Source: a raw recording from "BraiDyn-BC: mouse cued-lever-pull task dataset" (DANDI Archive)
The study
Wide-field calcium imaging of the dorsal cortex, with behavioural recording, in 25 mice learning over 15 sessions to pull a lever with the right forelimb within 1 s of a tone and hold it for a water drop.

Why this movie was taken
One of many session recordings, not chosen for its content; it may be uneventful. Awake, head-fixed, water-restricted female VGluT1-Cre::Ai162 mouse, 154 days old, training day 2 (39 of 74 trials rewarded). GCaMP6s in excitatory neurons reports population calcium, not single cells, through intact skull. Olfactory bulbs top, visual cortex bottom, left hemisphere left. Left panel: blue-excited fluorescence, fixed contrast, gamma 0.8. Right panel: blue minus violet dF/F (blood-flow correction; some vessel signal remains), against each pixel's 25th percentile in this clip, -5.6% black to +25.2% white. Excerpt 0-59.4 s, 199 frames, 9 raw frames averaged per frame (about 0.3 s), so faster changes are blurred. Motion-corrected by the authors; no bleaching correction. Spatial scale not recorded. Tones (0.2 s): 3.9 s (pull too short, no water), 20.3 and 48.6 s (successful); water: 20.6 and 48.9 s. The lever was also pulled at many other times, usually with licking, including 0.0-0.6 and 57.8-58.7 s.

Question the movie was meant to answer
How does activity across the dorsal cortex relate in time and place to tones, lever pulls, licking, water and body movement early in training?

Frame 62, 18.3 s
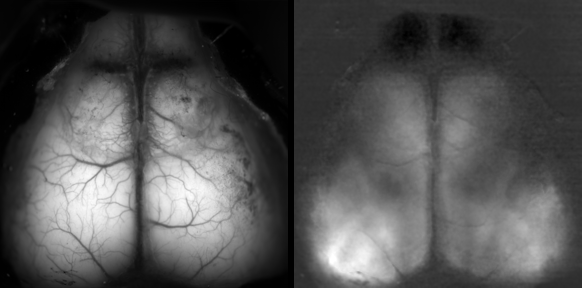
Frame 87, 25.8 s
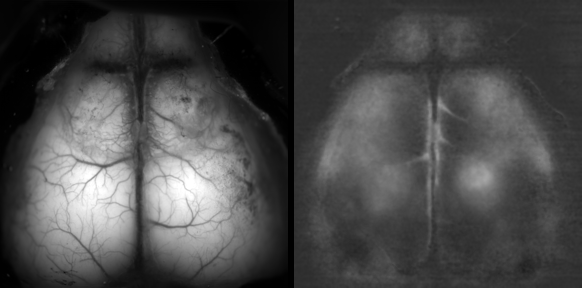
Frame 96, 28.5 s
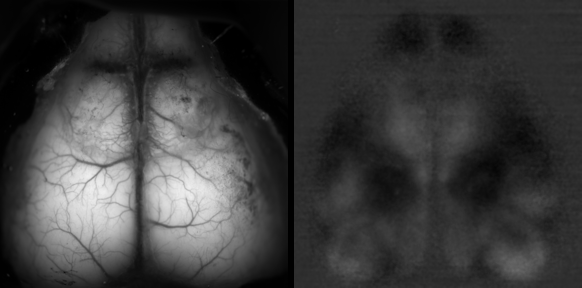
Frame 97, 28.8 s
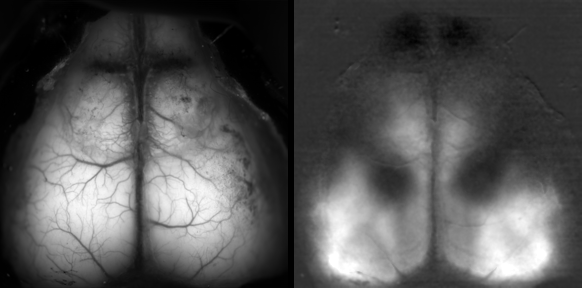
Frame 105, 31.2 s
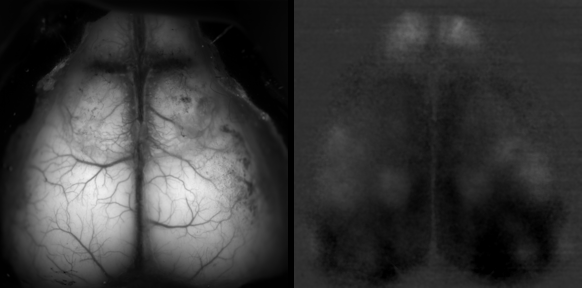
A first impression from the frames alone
Irregular, stereotyped bilateral posterior bursts with onset inside one 0.3 s frame. Frames show posterior cortex jumping from low or modest activity to the strongest signal in the cortex at 18.3, 28.8, 32.1, 35.1, 39.9, 41.7, 43.8, 47.4 and 56.4 s, with a similar areal map each time but a changing left/right lead. The earlier notes found no closer link to pulls than chance, similar size before blood correction, and similar events in other sessions. Inference: a shared thalamocortical, arousal, blink or eye-movement drive. The background explains none of these events.

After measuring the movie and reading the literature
Sudden two-sided bursts in mouse visual cortex
In one minute of recording, visual cortex on both sides of a mouse's brain brightened 11 times within a third of a second, in maps resembling one another and including midline areas; what sets the bursts off is not known.

The decisive test, aligning the bursts to eye, face and body video, could not be run here, so their trigger is unknown.

What is seen: visual cortex on both sides jumps 11 times in 59 s, including 9 of 9 times the first reader listed. Each rises 11-24% dF/F in one 0.3 s frame; the largest other one-frame rise is 7.4%. In the same mouse on day 4 events run down to the threshold, so a clean gap is shown only in the main movie. The sides rise together (r=0.90) and the stronger side varies. Onset maps are alike (mean r 0.81): lateral posterior cortex with retrosplenial and medial frontal strips.

Processing did not make them. Blue fluorescence alone shows nearly the same rise, the implied violet change is about 2% or less, and a 0.12 px shift moves the signal by 0.3%. A fixed per-pixel baseline cannot create a one-frame jump. Averaging nine frames limits timing and could merge faster events; one minute cannot give a session rate. Image steps at 9 of 11 bursts probably reflect registration following brightness, though movement is not excluded.

All 5 other movies contain events passing the rule; 4 of 5 resemble this one, in two sessions of this mouse and two other mice. The remaining mouse is not convincing.

Relation to behaviour: 5 of 11 bursts coincide with pulls. For those outside pulls, an apparent excess of later pulls vanishes when time since the last pull is matched (16 against 15.8 pooled). Hindlimb area and olfactory bulb are low just before bursts, and for bursts outside pulls the hindlimb signal stays low against matched frames in 3 of 3 sessions of this mouse but reaches significance in 0 of 3 other mice. Other large hindlimb rises start equally low, and choosing sharp rises favours low starts, so I do not claim a special quiet state.

Mechanism is untested. I favour spontaneous activation of a visual-retrosplenial-medial frontal network (0.5). Eye, face or body movement is the main rival (0.3); published saccades run at 3 per minute against 11 bursts here. Interictal-like events of GCaMP6 mice are bilateral, brief and of similar rate, but mainly antero-lateral, and the authors report none.

The passages read in the source paper do not describe the bursts; Fig. 7a may show such traces. The nearest paper opened reports spontaneous 5-Hz bouts in V1 with retrosplenial co-occurrence, a rhythm these averages would hide. What may be new is the medial frontal part in calcium. I score this as a new case of a known kind.

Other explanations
1. Blink, eye movement, twitch or whisk, or a drive locked to one (first reader's inference): about 0.3, untested. For: bilateral, abrupt, visual; 5 of 11 bursts coincide with pulls; image steps at 9 of 11 cannot rule out movement; saccades drive V1 without retinal input through the pulvinar (PMC9534749). Against: that paper gives 3.1 saccades per min; bursts here 11 per min.
2. Epileptiform (interictal-like) events of GCaMP6 mice: about 0.1. For: bilateral, >10% dF/F, brief, about 0.18 Hz, within the published 0.1-0.5 Hz; 7 main-movie peaks of >20% prominence, 0.4-1.3 s wide. Against: published events are largest antero-laterally and usually weaker or rarer in visual and retrosplenial cortex; the dataset authors report none. The width test needs faster frames.
3. Light leak to the eyes: about 0.05. The task ran in darkness with shields and sealed gaps; pixels cannot exclude it.
4. Displacement, registration, saturation, blood flow, averaging or baseline as the whole cause: <0.02. Averaging could still merge faster events into one.
5. Pull preparation: about 0.05 or less for bursts outside pulls (matched test null); not tested for the 5 of 11 that coincide with pulls.

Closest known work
Nearest opened: PMC12894671 (passages). Voltage imaging in awake mice; spontaneous 5-Hz bouts in V1 (median 480 ms), with retrosplenial co-occurrence. Same: visual plus retrosplenial, sub-second, spontaneous. Differs: voltage, oscillatory; co-occurrence quantified mainly for evoked bouts; no medial frontal part found in the passages read. A 5 Hz rhythm is nearly invisible in 0.3 s averages, so it may be the same phenomenon. Left as possibly new: bilateral calcium bursts with a medial frontal part, in a lever task.
PMC5604087 (opened): epileptiform events in GCaMP6 lines. Same: bilateral, large, brief, similar rate. Differs: mainly antero-lateral, different reporter lines.
PMC9671502 (opened, passages): slow activity before self-initiated lever pulls, strongest in limb and motor cortex, weak in visual cortex. No posterior bursts found in the passages read.
PMC9534749 (opened, passages): saccade drive of V1 via pulvinar; differs in rate, and cells not area maps.
PMC11209646 (opened, passages): widefield voltage and pupil; slow coupling, no burst events in the passages read.
PMC5328594 (opened, passages): spontaneous mesoscale cortical motifs in awake and anaesthetised mice; same general kind.
PMC7096182 and PMC9876570 (not opened, search listing only): retrosplenial modulation around hippocampal ripples; a lead, not tested.

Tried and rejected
- Burst-to-pull link. Unmatched: main 9 of 11 bursts (82%) with a pull onset -0.35 to +1.25 s, null 46%, p=0.016; day 4 58% against 39%, p=0.15. Strictly 0-1.2 s: main 6 against 4.0, p=0.165; pooled 23 against 13.7, p=0.003. Matched for time since the last pull: null in all six movies and pooled. Rejected for bursts outside pulls.
- A low state specific to bursts: not supported, because non-burst hindlimb rises start equally low.
- Image displacement as proof of body movement: uninformative. The estimator recovered a synthetic 0.1 px y shift as 0.07-0.12 px.
- Prominence-width separation from epileptiform events: inconclusive at 0.3 s sampling.
- Left-right timing lead: not resolvable.
- One planned search was refused, allowance used up.

